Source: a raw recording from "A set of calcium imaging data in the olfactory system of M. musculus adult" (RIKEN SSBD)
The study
In vivo two-photon GCaMP imaging of sensory neuron cell bodies, their axon terminals in glomeruli, and mitral/tufted cells. The collection was made to compare activity under different nasal airflows and during odors at several dilutions.

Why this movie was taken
It is one recording of a mixture series with periodic or continuous airflow, not chosen for what it shows. It films mitral/tufted cells (dendrites in glomeruli, inferred); GCaMP variant not recorded. Label-inferred conditions: valeraldehyde + amyl acetate 'VALaa' 1:100000, proportions unknown; periodic airflow, one artificial sniff per 0.6 s. Odor times are not recorded; the first of six presentations is put at about 48 s, inferred from sampled trials of the series. Both panels show the same 509 x 24 µm strip. Top: fluorescence (gray, lightly smoothed). Bottom: dF/F against the 41-46 s mean, 4 µm blur: black no change, red +30%, yellow +80%, white +150% or more, blue -25%, cyan -50%. 188 frames, 0.106 s apart, each the mean of 3 scans, cover 41.0-60.8 s of 315 s. No motion or bleaching correction; detector offset not subtracted; dim areas may be noisy.

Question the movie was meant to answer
Does fluorescence along the strip change with the airflow or around the inferred odor time, and if so where, when and in which direction?

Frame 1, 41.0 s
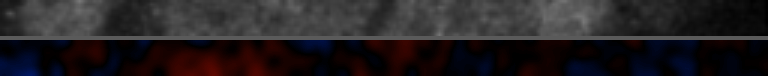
Mitral and tufted cells, the olfactory bulb's output neurons, are idling here before the inferred first odor. Each typically sends one apical dendrite into a single glomerulus, where its tuft receives glutamate from sensory axons that share one odorant receptor; periglomerular and short-axon cells shape that input, and mitral/tufted axons carry the result to cortex. GCaMP brightens as calcium enters through active synapses and spiking, so a glomerulus reports the pooled activity of its tufts.

Resting fluorescence forms broad patches, some 60 to 140 µm wide, separated by darker gaps. These are probably one or more dendrite-filled glomeruli each, with the gaps perhaps cell-body rims or vessel shadows. One end of the strip is dim, so its ratios are least reliable.

Air is drawn through the nose every 0.6 s, about six frames per cycle. In other work, airflow alone can drive sensory neurons mechanically, and odor adds receptor-specific input that local inhibition can turn into excitation or suppression. Calcium is near baseline: one wide patch is modestly raised and scattered spots are slightly low. The raised patch could be a sniff-phase or spontaneous fluctuation, but one frame cannot separate that from noise or brain movement.

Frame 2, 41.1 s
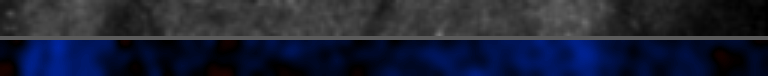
The mitral/tufted tufts have probably entered a trough of input between two airflow pulses. Within one 0.1 s step, GCaMP fluorescence falls along most of the strip, to about 10-11% below baseline in the bright patch near one end and in the one bordering the dim end. The wide patch that was raised a moment ago is now slightly below baseline, so it was not holding a sustained response.

Separate glomeruli could dip together because the sniff cycle paces their input: in other work, sensory axons and mitral/tufted cells follow airflow even without odor, tufted cells most clearly in calcium signals (PMC7378796). The fall is quick for GCaMP decay, but could occur if airflow-driven calcium already supports much of the resting fluorescence. A small focal shift from brain movement is the alternative. The smaller change in the dim end and gaps does not settle this, because unsubtracted detector offset would mute their ratios. In separate recordings of this strip under continuous airflow, no 0.6 s swing appears, so the pulsed air is the likely pacemaker. A sniff-driven dip should recur every six frames or so.

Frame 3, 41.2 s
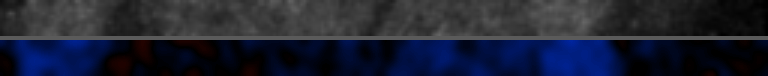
The low calcium signal now looks more like a property of particular glomeruli than of the whole strip. The bright patch near one end stays about 9% below baseline for a second frame, and the one bordering the dim end dips slightly further, to about -12%, with both deficits stopping near the patch edges. Between them, the similarly bright broad region is mixed: part is at baseline and part is 7-8% low, so detector offset alone cannot explain the contrast.

Mitral/tufted tufts sharing a glomerulus share receptor input and local inhibition, so they could sit together in a trough between sniffs while neighbours with weaker airflow drive stay near baseline. That patchiness fits unequal airflow drive, although a lasting focal shift could also dim some patches more than others. The dim end and the gaps only flicker around zero. Recovery of these two patches in step with the next sniff would be the useful test.

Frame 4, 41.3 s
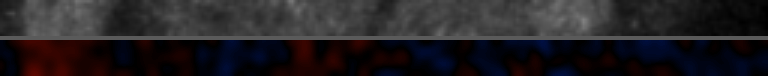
The tufts in the two low patches have probably just received a fresh pulse of excitation, perhaps from the next artificial sniff. GCaMP fluorescence in the patch near one end swings from about 9% below baseline to 5% above it in a single 0.1 s step, while the patch bordering the dim end returns only to about baseline. The broad region between them stays mixed and close to zero, and the dim end merely flickers.

Calcium entry through active synapses can brighten GCaMP this quickly. The unequal rebound could mean that airflow drives one glomerulus more strongly, or at an earlier phase, than the other; a simple shared movement should not give neighbouring patches different timing. The recovery also argues against a lasting focal shift, but a brief brain movement that reversed could look similar. One dip and rebound is not yet a rhythm; a repeat of the low phase near 41.7 s would support sniff pacing.

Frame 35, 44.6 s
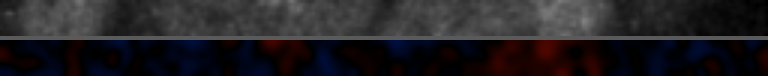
The tufts have been following the artificial sniffs since 41.3 s: about every 0.6 s, calcium swings up and back around an unchanged pre-odor baseline. In the patch near one end each cycle runs from about -10% to +12%, and the low phase predicted for 41.7 s came on time. The patch bordering the dim end swings as widely, the broad middle less, and the dim end hardly at all.

At 44.6 s one such pulse is ending. Fluorescence rose at 44.3-44.4 s, reached +16% in the patch bordering the dim end and +8-10% in the patch near the other end, then largely collapsed. Airflow-driven synaptic input probably produces the rhythm, since the same glomeruli lack it in separate recordings under continuous airflow. Tissue does not slide sideways measurably with it, and regions of similar resting brightness swing by different amounts; a small focal movement paced by the air remains possible.

The patch near one end is not driven harder than the other, as I suggested at 41.3 s, since their swings are equal on average. It does tend to peak slightly earlier, although not in this cycle.

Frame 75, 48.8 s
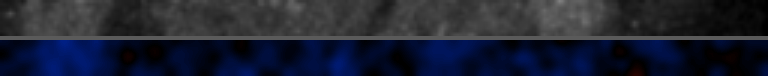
The mitral/tufted tufts show no odor-evoked excitation yet, although the inferred first presentation began about 0.8 s ago; they are still following the airflow. GCaMP fluorescence is modestly below baseline along most of the strip, deepest at about -9% in the patch near one end.

This is the usual low phase between sniffs. At 48.6 s both end patches were raised, most strongly the one bordering the dim end at about +12%. By 48.7 s only that patch stayed clearly above baseline, and 0.1 s later it too was slightly low, a lag seen on average throughout the pre-odor cycles. The trough is no deeper than earlier ones, which reached about -8 to -13% in the patch near one end, so there is no sign of odor-recruited inhibition. Odor may not yet have reached the epithelium, as its true delivery time is unknown.

The broad middle region dips as well, so low phases are not confined to particular glomeruli, as I proposed at 41.2 s; they differ mainly in depth.

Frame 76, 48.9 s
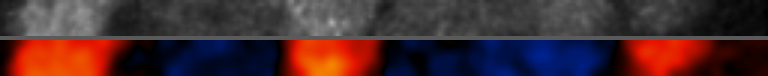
The mitral/tufted tufts of three separate glomeruli have just been strongly excited, very probably by the odor. Within 0.1 s, GCaMP climbs from slightly below baseline to roughly 30-55% above it in three sharply bounded domains: the patch near one end, a portion of the broad middle region, and dim tissue just beyond the bright patch bordering the dim end. They are about 60, 46 and 42 µm wide, plausible slices through mouse glomeruli, whose median effective diameter is near 78 µm (PMC12686850). Probably their receptors bind valeraldehyde or amyl acetate, and one pulse of odorized air makes sensory axons release glutamate together.

Tissue between them stays slightly below baseline, so brain movement cannot easily explain this pattern. Lateral inhibition could hold neighbours down, but their deficit matches the pre-odor sniff trough and preceded this rise.

The resting patches were a poor map of glomeruli: the middle region contains a distinct responding unit, and the bright patch near the dim end is not yet recruited.

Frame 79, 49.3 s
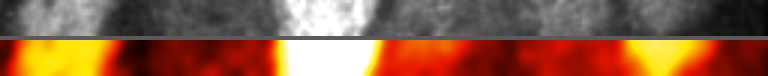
The tufts of the three odor-excited glomeruli reach their calcium peak within about 0.2 s. The middle one passes +150% in the ratio; its raw fluorescence, though partly saturated, implies roughly +200%. The two outer ones peak near +90-105% at 49.2 s and have already slipped to about +75-90% by 49.3 s. One pulse of odorized air probably delivers a synchronized glutamate volley, and continued firing plus slow GCaMP decay hold much of the signal. Unequal receptor affinity could explain the different amplitudes. Borders between responders and weaker tissue remain clear, so the strong excitation stays confined to these glomeruli.

Neighbouring tufts follow about one frame later and more weakly: below baseline at 48.9 s, they reach roughly +10-40% by 49.2 s. The strongest neighbour lies beyond a slightly weaker strip bordering the middle glomerulus, and scattered light from that glomerulus should have risen with it, without delay. Weaker receptor input is likelier there, though the faintest rises could be flicker.

The bright patch near the dim end is now recruited modestly, to about +25%; lateral inhibition gains no support.

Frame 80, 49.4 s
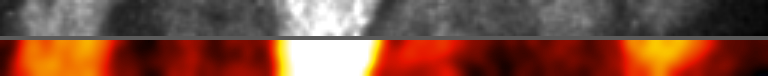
The odor-driven glomeruli remain excited, but calcium slips about 0.5 s after their response began, mostly in the responders themselves. In one 0.1 s step, tufts in the two outer responders fall from roughly +75-90% to +55-65%, losing 13-15% of their total fluorescence. The middle glomerulus loses only about 5%, judged from its raw signal because the ratio is saturated. Neighbouring tufts lose less than a tenth, dropping to about +10-15%, except that the strongest keeps nearly +30%.

Glutamate release is probably waning between two pulses of odorized air. So unequal a loss is hard to explain by a shared focal shift alone and fits fading synaptic drive. Separate recordings under continuous airflow show a dip at the same stage of the response, although a shallower one, so pulsed odor delivery may set it as much as the sniff does. It arrives about one 0.6 s cycle after the low phase at 48.8 s, as either explanation predicts.

The weak neighbours have no plateau; the faintest of them are close to flicker.

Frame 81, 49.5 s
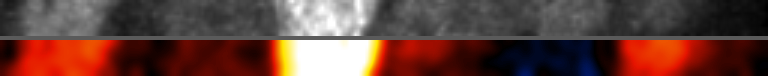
Calcium signal in the odor-driven tufts is falling for a second step, yet all three glomeruli remain clearly excited. The two outer responders drop from about +55-65% to +35%, and the strongest weak neighbour halves to about +15%. The middle glomerulus still reads +150% or more across most of its width, but its raw fluorescence is visibly dimmer, losing about 8% of its total.

Glutamate release has probably waned late in the pulse, letting calcium clear. The weakly excited patch bordering the dim end also slips, from about +13% to slightly below baseline. That loss is as large as its own pre-odor swings with each sniff, so its ordinary low phase, superimposed on the end of a small odor response, explains it without a new movement. Losses still vary, from about 5% in the weakest region to 15% in an outer responder. The patch's small deficit matches pre-odor troughs and is not evidence of lateral inhibition.

If a pulse paces the fall, the responders should rebound within the next frame or two.

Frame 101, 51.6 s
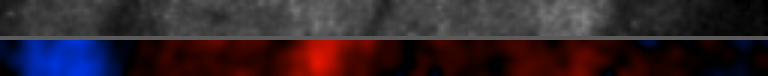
The tufts near one end have swung from odor excitation into suppression, and their sniff-by-sniff response has nearly vanished. As predicted, the responders surged again at 49.7-49.8 s, the outer two to about +80-97%. All then declined; the glomerulus near one end crossed baseline by 50.3 s and now lies 17-23% below it, within nearly the same borders. Its swing with each sniff has shrunk from about ±11% to ±2%, while the patch bordering the dim end still swings fully.

A focal shift or vessel dilation might dim one glomerulus, but neither readily abolishes its rhythm alone. Its sniff-driven input has probably been silenced, by adapted sensory axons, presynaptic inhibition or inhibition of the tufts. In other work, suppression of these tufts nearly always came with reduced glutamate signal (PMC8059884), which favours weaker input. The same glomerulus responds as strongly in continuous-airflow recordings yet then falls only 2-3%, as expected if pulsed air supplies the resting drive being lost.

The middle responder, though more excited, decays with a time constant near 0.3 s and keeps about +18%, with a core near +25%. The dim-end responder is near baseline. Suppression therefore does not simply scale with excitation.

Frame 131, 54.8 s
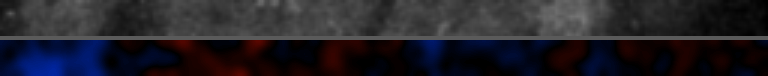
The tufts in the suppressed glomerulus near one end are recovering, slowly, and so is their answer to each sniff. Averaged over sniffs, their signal has risen from about -19% to -12%, and the gap to other tissue has shrunk from about 19% to 11%. Their swing with each sniff has grown back from about ±2% to ±8%, so the signal now wavers from -21% to -4% within half a second. Neighbouring tissue rises and falls with it, as it did before odor.

The joint return of resting level and sniff response fits sensory drive coming back, for example as axons recover from adaptation or presynaptic inhibition fades. A purely vascular change or a lasting focal shift should have restored the brightness without so large a change in the rhythm, though inhibition of the tufts themselves is not ruled out.

The middle responder keeps an intermittent excess: it averages about +8-12% per sniff, with brief rises such as +15% at 54.5 s and lapses to +2% between them. This is probably lingering odor input or irregular firing rather than steady excitation. The dim-end responder stays near baseline.

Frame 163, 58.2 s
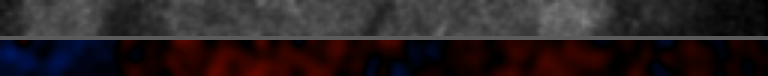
The tufts in the suppressed glomerulus keep recovering, and about nine seconds after odor excitation they again answer each sniff almost fully. Calcium swings together along the strip: within about 0.2 s this glomerulus goes from -19% to -3%, while the patch bordering the dim end moves from -15% to +5%. The shallow deficit now is therefore partly a phase of the sniff. Averaged over sniffs, however, its mean has risen since 54.8 s from about -12% to -8%, and its gap to other tissue has narrowed from about 11% to 8%. Its swing is back to nearly ±10%, close to the ±11% before odor.

The rhythm has thus returned sooner than the resting level. A single bout of GABA release would rarely last this long; adapted sensory axons regaining sensitivity or lingering presynaptic inhibition fit better. A slow vascular change could still add to the remaining offset.

The middle responder is close to its surroundings on average, with a brief rise at 57.6 s, to about +14% in its core. Similar flashes occur there before odor in other recordings of this strip, so this one may be spontaneous. The dim-end responder stays near baseline.

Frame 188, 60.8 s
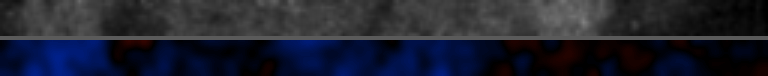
The tufts in the long-suppressed glomerulus near one end have largely recovered, roughly 11-12 s after odor excitation, even though they look low again now. At 60.5 s they sat near baseline, and at 60.6 s they rose to about +5% with the rest of the strip. Averaged over the last sniffs they remain about 5% low, a quarter of the earlier deficit, and swing by nearly ±10% with each sniff, almost as before odor. Their present -10% belongs to a shared low phase that also takes much of the middle region to about -7%; this glomerulus often dipped deepest before odor too.

Recovery has been gradual. Resensitized sensory axons or fading inhibition would restore both the resting level and the sniff response; vascular recovery or reversal of a focal shift could explain only the former easily.

The shared rise at 60.6 s lingers in the bright patch bordering the dim end before fading, repeating the 48.6-48.8 s sequence 20 sniff cycles later. Such constant timing supports sniff-locked input that reaches glomeruli at slightly different phases.

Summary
Sensory axons sharing a receptor excite mitral/tufted tufts in one glomerulus, and local interneurons shape the output. From 41.0 to 48.8 s, the tufts followed the airflow: signal swung every 0.6 s, by about ±11% in the patch near one end and the patch bordering the dim end, and less elsewhere.

At 48.9 s, three bounded domains, probably glomeruli, were excited together. The middle one reached roughly +200% and the outer two about +90-105%, while neighbours rose later and weakly. The responders dipped near 49.5 s and surged again at 49.7-49.8 s. The end glomerulus then crossed baseline by 50.3 s and lay near -20% at 51-52.5 s. Its swing with each sniff fell to about ±2%, then returned to nearly ±10% by 57 s, while its mean climbed gradually to about -5% by 60 s. The middle glomerulus instead kept a small, intermittent excess until about 54.7 s.

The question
The answer is yes for both. Around the inferred odor time, signal rises sharply in three domains (48.9-49.2 s), while tissue between them starts slightly below baseline and then rises weakly. One responder afterwards goes below baseline for about ten seconds.

With the airflow, signal swings both ways along much of the strip, before and after odor. The second periodic-airflow recording of this strip shows the same 0.6 s rhythm, and two continuous-airflow recordings lack it, so pulsed air drives it. Sideways movement is negligible, glomeruli differ consistently in timing by tens of milliseconds, and one glomerulus loses the rhythm after odor while others keep it. These favour neural input, though a small focal movement may add to it. The double odor peak also appears under continuous air, so odor pulses may cause it. Odor timing is inferred, and only one presentation per recording was examined.

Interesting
1. Suppression in the end glomerulus removed its sniff response as well as lowering its resting signal. It recurred in the other periodic recording but was only 2-3% under continuous airflow, despite equal excitation. Probably the odor silences input that pulsed air normally drives, through adapted axons or presynaptic inhibition; in other work, suppressed tufts nearly always showed reduced glutamate signal (PMC8059884). I am confident of the lost rhythm, less so of its cause. Imaging axon terminals, then blocking GABA-B receptors, would separate these.

2. The strongest responder showed no matching undershoot; its core stayed near +25% at 51.6 s and flickered afterwards. Perhaps a subset of tufts keeps firing, or sensory input adapts less there. The other three recordings show the same lack of undershoot, although brief flashes also occur in this core before odor. Sparse labelling could identify the cells.

3. Neighbouring tufts rose about 0.1 s after the main responders, to about +10-40%, and the strongest fell back while the middle glomerulus stayed bright, so scattered light is not the main cause. Two of these neighbours rose more in both periodic recordings (about +25-65%) than in the continuous ones (about +5-20%). Air pulses may add to weak odor input. Each odorant alone at several dilutions, with terminal imaging, would show whether those glomeruli receive direct input.

